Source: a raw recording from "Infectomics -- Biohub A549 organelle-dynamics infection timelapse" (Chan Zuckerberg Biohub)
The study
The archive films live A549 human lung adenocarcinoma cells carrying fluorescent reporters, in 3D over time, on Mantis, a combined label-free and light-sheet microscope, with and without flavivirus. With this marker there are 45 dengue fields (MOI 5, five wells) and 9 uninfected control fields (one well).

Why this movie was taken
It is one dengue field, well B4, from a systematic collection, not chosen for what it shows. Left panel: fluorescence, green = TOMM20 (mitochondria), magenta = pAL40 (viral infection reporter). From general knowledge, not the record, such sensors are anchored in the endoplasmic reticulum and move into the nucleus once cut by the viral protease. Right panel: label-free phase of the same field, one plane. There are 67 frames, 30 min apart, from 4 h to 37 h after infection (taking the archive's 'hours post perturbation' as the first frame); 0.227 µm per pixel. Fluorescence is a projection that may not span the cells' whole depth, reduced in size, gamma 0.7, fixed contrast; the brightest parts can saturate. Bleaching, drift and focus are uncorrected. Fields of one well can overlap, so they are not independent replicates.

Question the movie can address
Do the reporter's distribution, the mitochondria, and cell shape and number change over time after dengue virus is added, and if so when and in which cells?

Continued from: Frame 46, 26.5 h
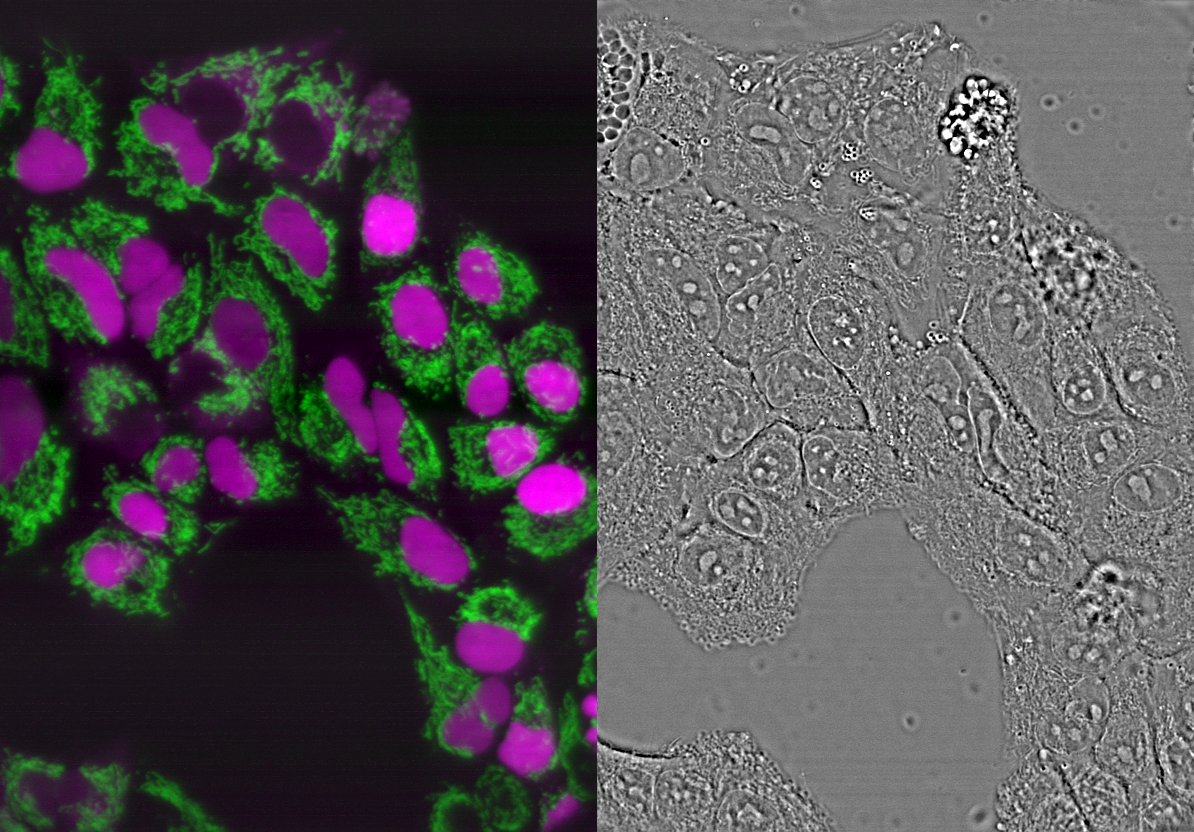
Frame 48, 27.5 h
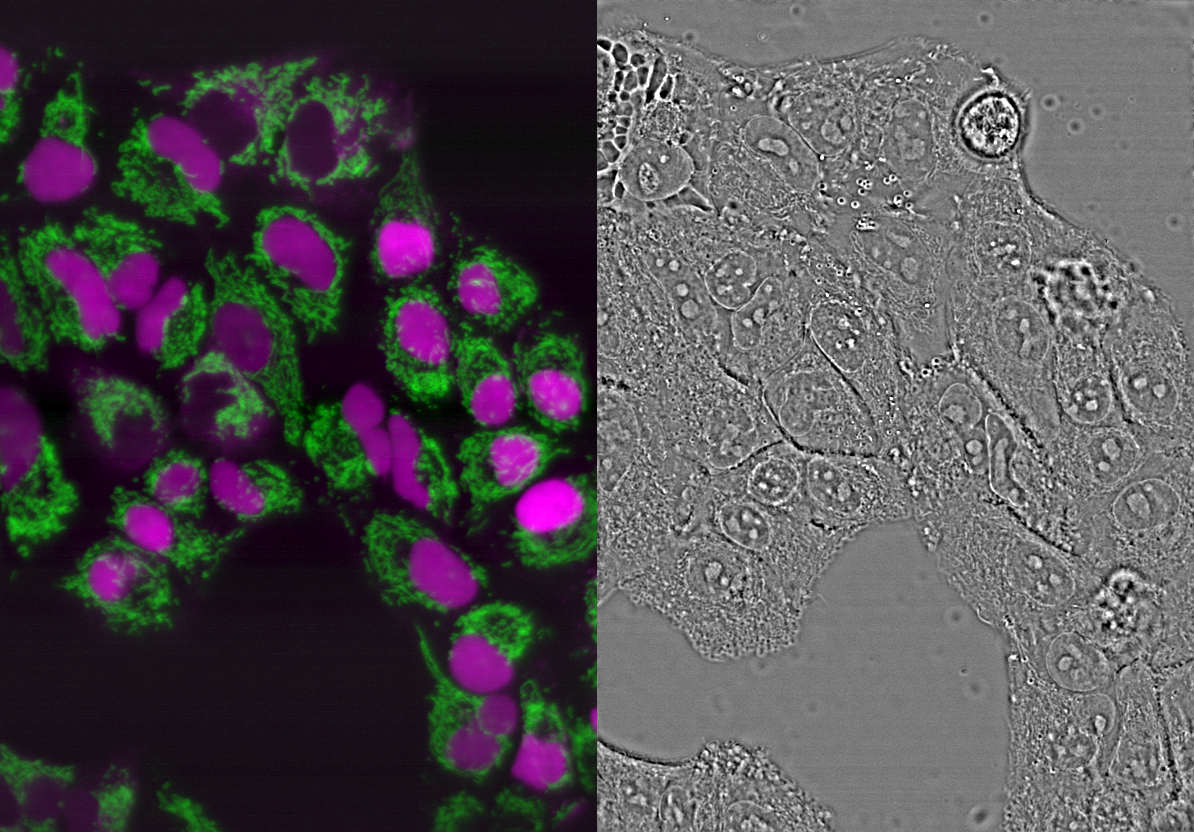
The corpse at the upper right passes from a cluster of blebs to one rounded body, as an uncleared dead cell does when its blebs merge and swell. By 27 h the beads are replaced by one smooth, refractile sphere that still holds reporter haze. By 27.5 h the sphere is larger and the haze fainter, but both markers are at a low point across the whole field, so the dimming does not show that the membrane has ruptured. Swelling toward secondary necrosis is plausible only. The two older corpses are again distinct bead clusters, so their fading at 26.5 h was probably focus rather than disintegration.

The bright sister survives, with fine mitochondrial threads now visible over its nucleus, so its weak TOMM20 signal need not mean damage. One of the V-forming mid-island nuclei narrows to a waist without cell rounding, which fits continued deformation.

At the upper left, the vacuole honeycomb spreads next to a reporter-positive cell, whose mitochondria narrow to a strip above its nucleus while dark gaps or vacuoles outline it in a spiky shape. The neighbour probably squeezes it, or it begins to vacuolate too. Its nucleus keeps its signal, so death is not established. No new division is evident.

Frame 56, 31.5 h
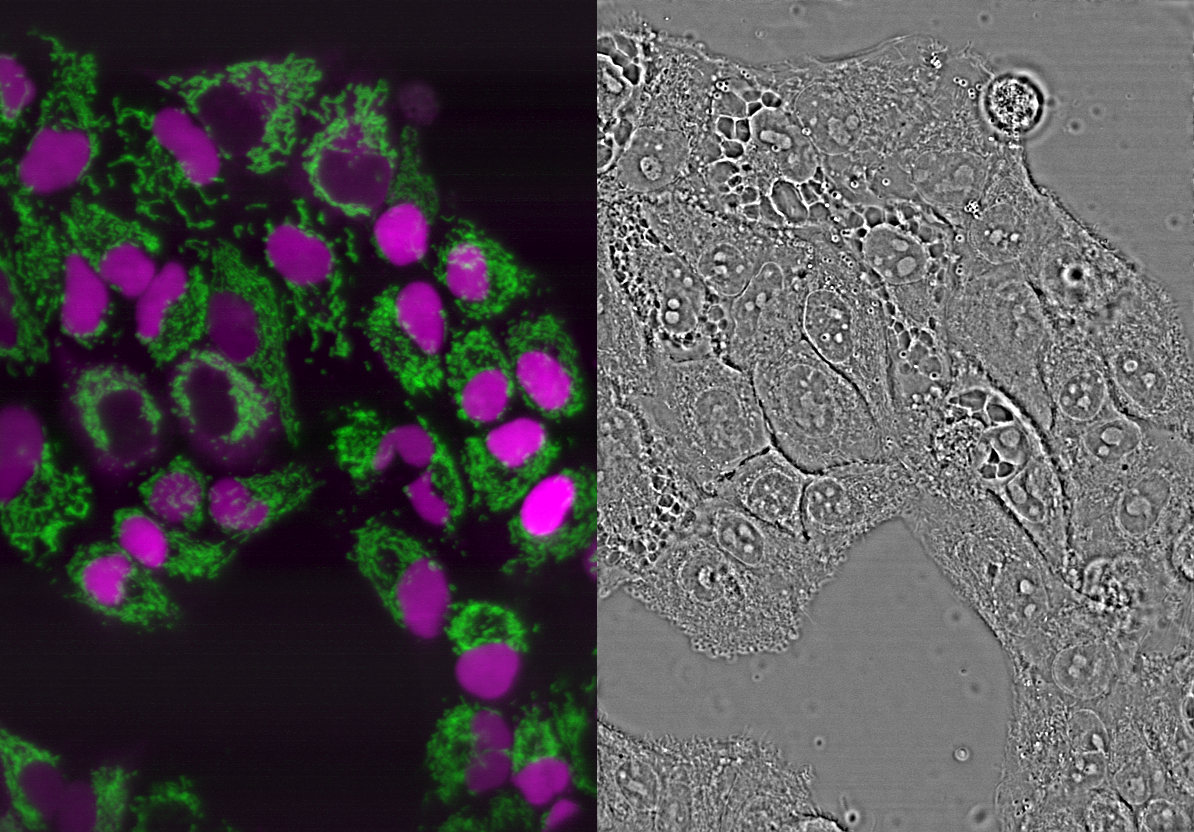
Large clear vacuoles now swell inside several more reporter-positive cells, a slower change than the earlier blebbing deaths. The V-forming pair fills with small vacuoles by 28.5–29 h; they enlarge, probably by fusion, into broad compartments by 31.5 h, when one nucleus curls into a hook and mitochondria are pushed aside. Vacuoles also appear around the elongated upper-left nucleus by 29 h and in other positive cells, including some at the left, by about 31 h. Nuclear reporter and TOMM20 threads persist, so these cells are not yet visibly ruptured. In other work, Zika causes ER-derived vacuolation and paraptosis-like death (PMC6971992); a similar response to dengue, or swollen endosomes, is plausible, but neither compartment is labelled. The dim lower pair lacks obvious vacuoles, while one dark upper-island nucleus now fills modestly.

At the lower edge, a cell without visible nuclear reporter rounds up at 30.5 h, probably for mitosis, though the field edge cuts it. The squeezed upper-left cell has flattened again, so compression by its vacuolated neighbour explains its spiky shape better than dying. The upper-right corpse stays one sphere with faint reporter haze, so it still retains some protein.

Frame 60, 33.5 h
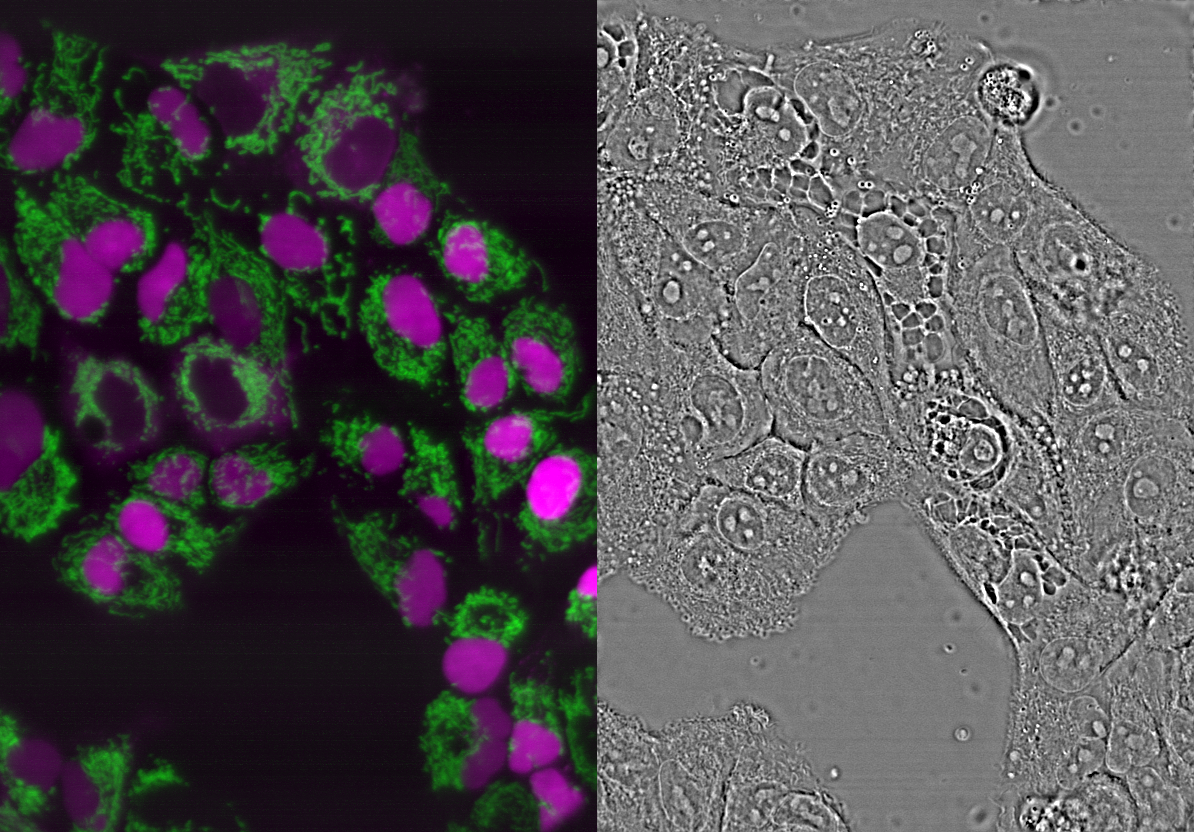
Vacuolation now takes different courses between cells: it deepens in some, begins in another and reverses in others. In the V-forming pair, the broad compartments reorganise into a crescent around one nucleus, whose hook rounds out by 32.5 h, so that deformation was probably mechanical and elastic rather than nuclear breakup. Its partner's nucleus narrows to a small wedge, through compression, tilting or early shrinkage. Vacuoles also enlarge around the elongated upper-left nucleus and the mid-field neighbour, and a honeycomb emerges in the reporter-positive island-edge cell just below the pair from about 32 h.

The left-side cells, by contrast, lose most of their small vacuoles by 33 h while keeping nuclear reporter and mitochondrial threads. Vacuolation is therefore not an irreversible step to death; osmotic swelling and emptying of ER or endosomes could explain both directions. One dim lower-pair cell gains a round, mitochondria-free compartment, making dimness a weaker predictor of vacuole absence.

A beaded, blebbing cell appears at the lower edge by 32.5 h, probably dying, though it may have moved in. Surviving mitochondria remain threadlike.

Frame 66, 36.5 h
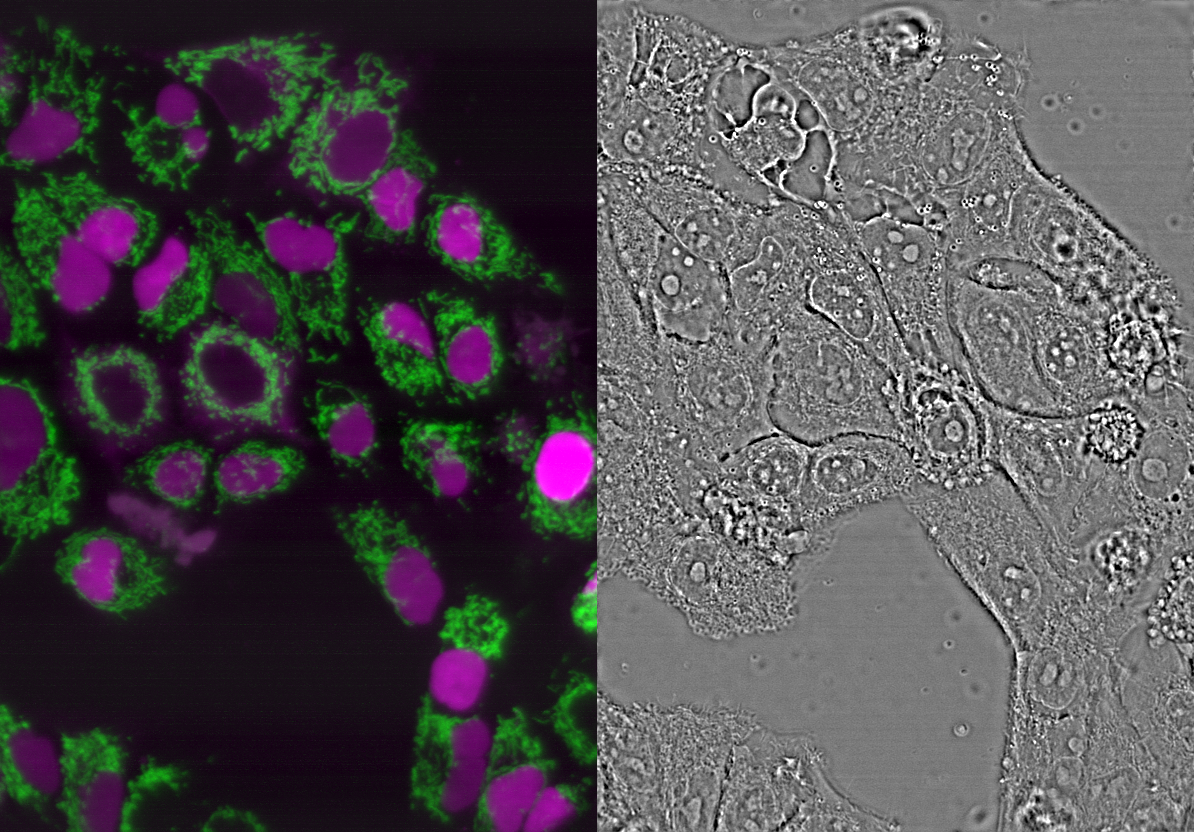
Death accelerates while vacuolation mostly eases, which weakens the idea that vacuoles lead directly to death. One strongly reporter-positive lower-island cell collapses between 34.5 and 35.5 h, losing its nuclear pool and mitochondrial network but leaving diffuse reporter over a blebbed remnant. At the right side, two positive neighbours shrink and fragment from 35 h. Their nuclei become small before fading, one still compact at 36 h, so the sequence fits apoptotic condensation followed by leakage or dispersal. Clustering could reflect similar infection timing or local toxicity; virus-specific causation needs controls.

Meanwhile, the mid-field and island-edge cells lose most of their honeycomb by about 35 h, with positive nuclei intact, and the V-pair's crescent shrinks. Around the elongated upper-left nucleus, vacuoles instead merge into larger compartments, apparently pinching it into two unequal lobes. The dim lower-pair compartment also disappears, so it was transient. One formerly dark upper-island nucleus fills further, supporting slow, late reporter release, while its neighbour and the dim pair stay dark. Surviving mitochondria remain threadlike.

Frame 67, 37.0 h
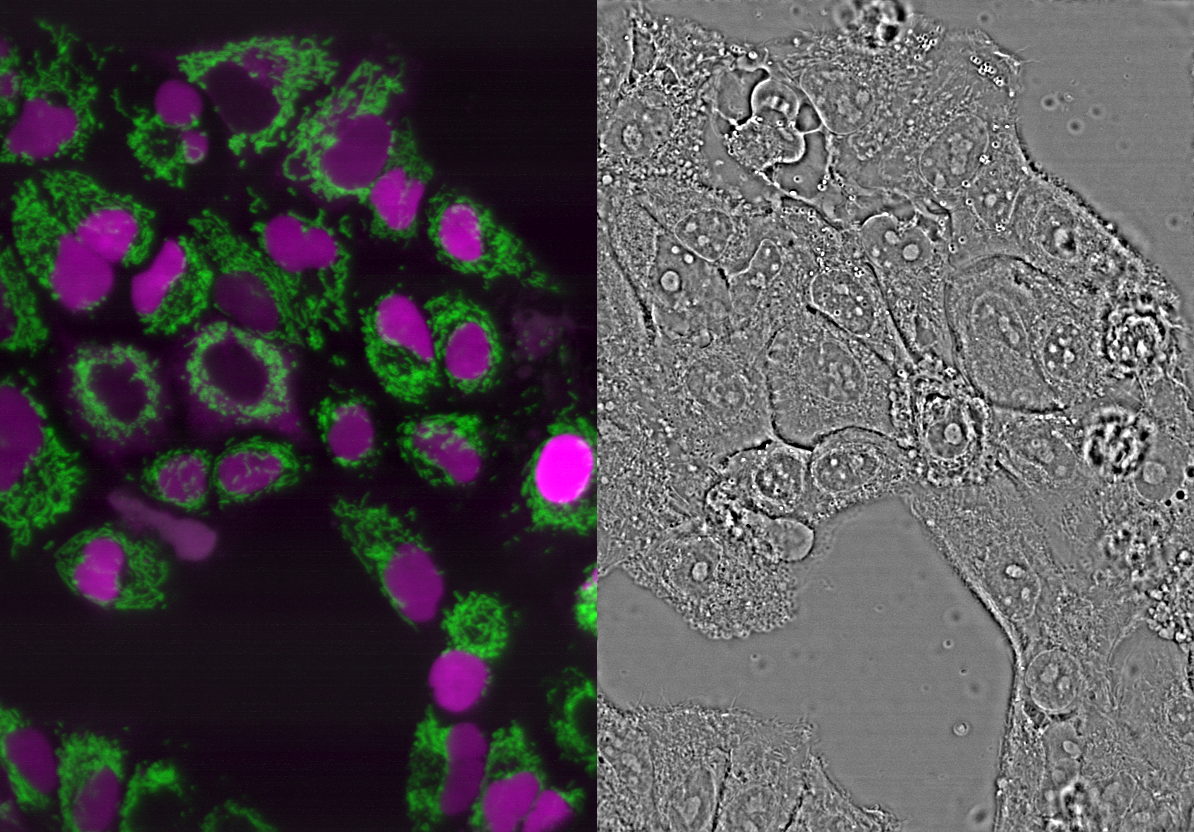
The vacuole-bearing cells continue to recover their shape in the final half hour. In the V-forming pair, the thin mitochondrial loop outlining one cell's shrinking vacuole is gone. The neighbour I take to be its partner regains a broad, oblong nucleus where only a small one showed at 36.5 h. So fast a return argues against the early nuclear shrinkage I considered, and favours released compression or tilting, or mitochondria no longer covering it. Around the upper-left cell, large vacuoles and two nuclear lobes persist.

The dead lower-island cell instead smooths from a ragged remnant into an elongated body with a rounded bulge, still holding diffuse reporter. This fits late swelling before complete leakage. The right-side corpses rearrange or disperse.

The film ends with most interphase nuclei reporter-positive, a few still dark, and mitochondria threadlike in survivors. Reporter release came hours before death where death occurred and did not at first block division, although no reporter-positive cell was seen to divide after 23 h. Nuclei in the uninfected fields, all from one well, never fill in this way, so release is probably due to dengue; what kills individual cells remains unproven.

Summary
Dengue's genome is translated at the ER. If pAL40 works like similar sensors, viral protease frees it from the ER so it enters the nucleus. At 4 h reporter was mostly cytoplasmic, with moderate signal in a few nuclei. It rose clearly in particular nuclei from about 7–9.5 h, matching the 8 h onset of a similar sensor (PMC9640912), and in more cells at 12–13 h and later. Reporter-positive cells kept dividing until about 23 h: their nuclear pool dispersed at mitosis and refilled daughter nuclei within about an hour, while several dark mothers gave dark daughters. Later divisions seen were in cells without visible nuclear reporter. Mitochondria shortened in many mitotic cells but stayed threadlike in most interphase cells, positive or not. Positive nuclei became indented or lobed from about 18 h. Blebbing deaths began at about 23 h, recurred at 24 and 26 h, and clustered from about 32.5 h. Large vacuoles appeared in one edge cell from 24.5 h and in more cells from about 28.5–29 h, and shrank in many by 37 h. A few nuclei stayed dark to the end.

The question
Largely answered. The reporter's redistribution is clear cell by cell: compare 4, 13 and 19.5 h, with dark nuclei at 26.5 and 37 h arguing against a field-wide brightness change. Two other dengue fields show the same rise in strongly filled nuclei, while three uninfected fields (one well) show none through 37 h, so spontaneous leak, light exposure or crowding is an unlikely cause of release. Cell shape also changes, through mitotic rounding (13 and 19.5 h), nuclear deformation (19.5 and 26.5 h), and vacuoles and corpses (37 h). Coarse, high-contrast phase texture from vacuoles and corpses grows severalfold after about 26 h in all three dengue fields but not in the uninfected ones, which links vacuolation and death to infection without showing the mechanism. Cell number rises by division, then deaths offset it; cells crossing the field edge prevent an exact count. Mitochondria show no general fragmentation or collapse before death, though subtle change was not measured. TOMM20 fades by a similar amount in uninfected fields, so that fading is not an infection effect.

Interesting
1. The dark upper-island pair, probably sisters born at 17.5 h, diverged: both nuclei were dark at 26.5 h, but one then filled steadily to 37 h while the other stayed dark. Late infection, slow replication or unequal inheritance of viral RNA could explain this. Divergence is fairly certain, cause unknown. Test with lineage tracking, viral RNA FISH, and blocking antibody added after entry.

2. Large vacuoles shrank in several reporter-positive cells without death, suggesting reversible ER or endosomal swelling rather than commitment to die. Reversal is fairly certain, compartment unknown. Test with ER and endosome markers and a dengue protease or replication inhibitor.

3. Sisters that filled together met different fates: the teardrop's upper daughter died at 26 h, while the lower one survived to 37 h. No reporter-positive cell was seen to divide after 23 h, although cells in uninfected fields divided to the end. Released reporter therefore does not time death, and late infection may stop the cell cycle. The different fates are fairly certain; the division block is tentative because few cells are involved. Test with a cell-cycle reporter, a caspase sensor and more wells.

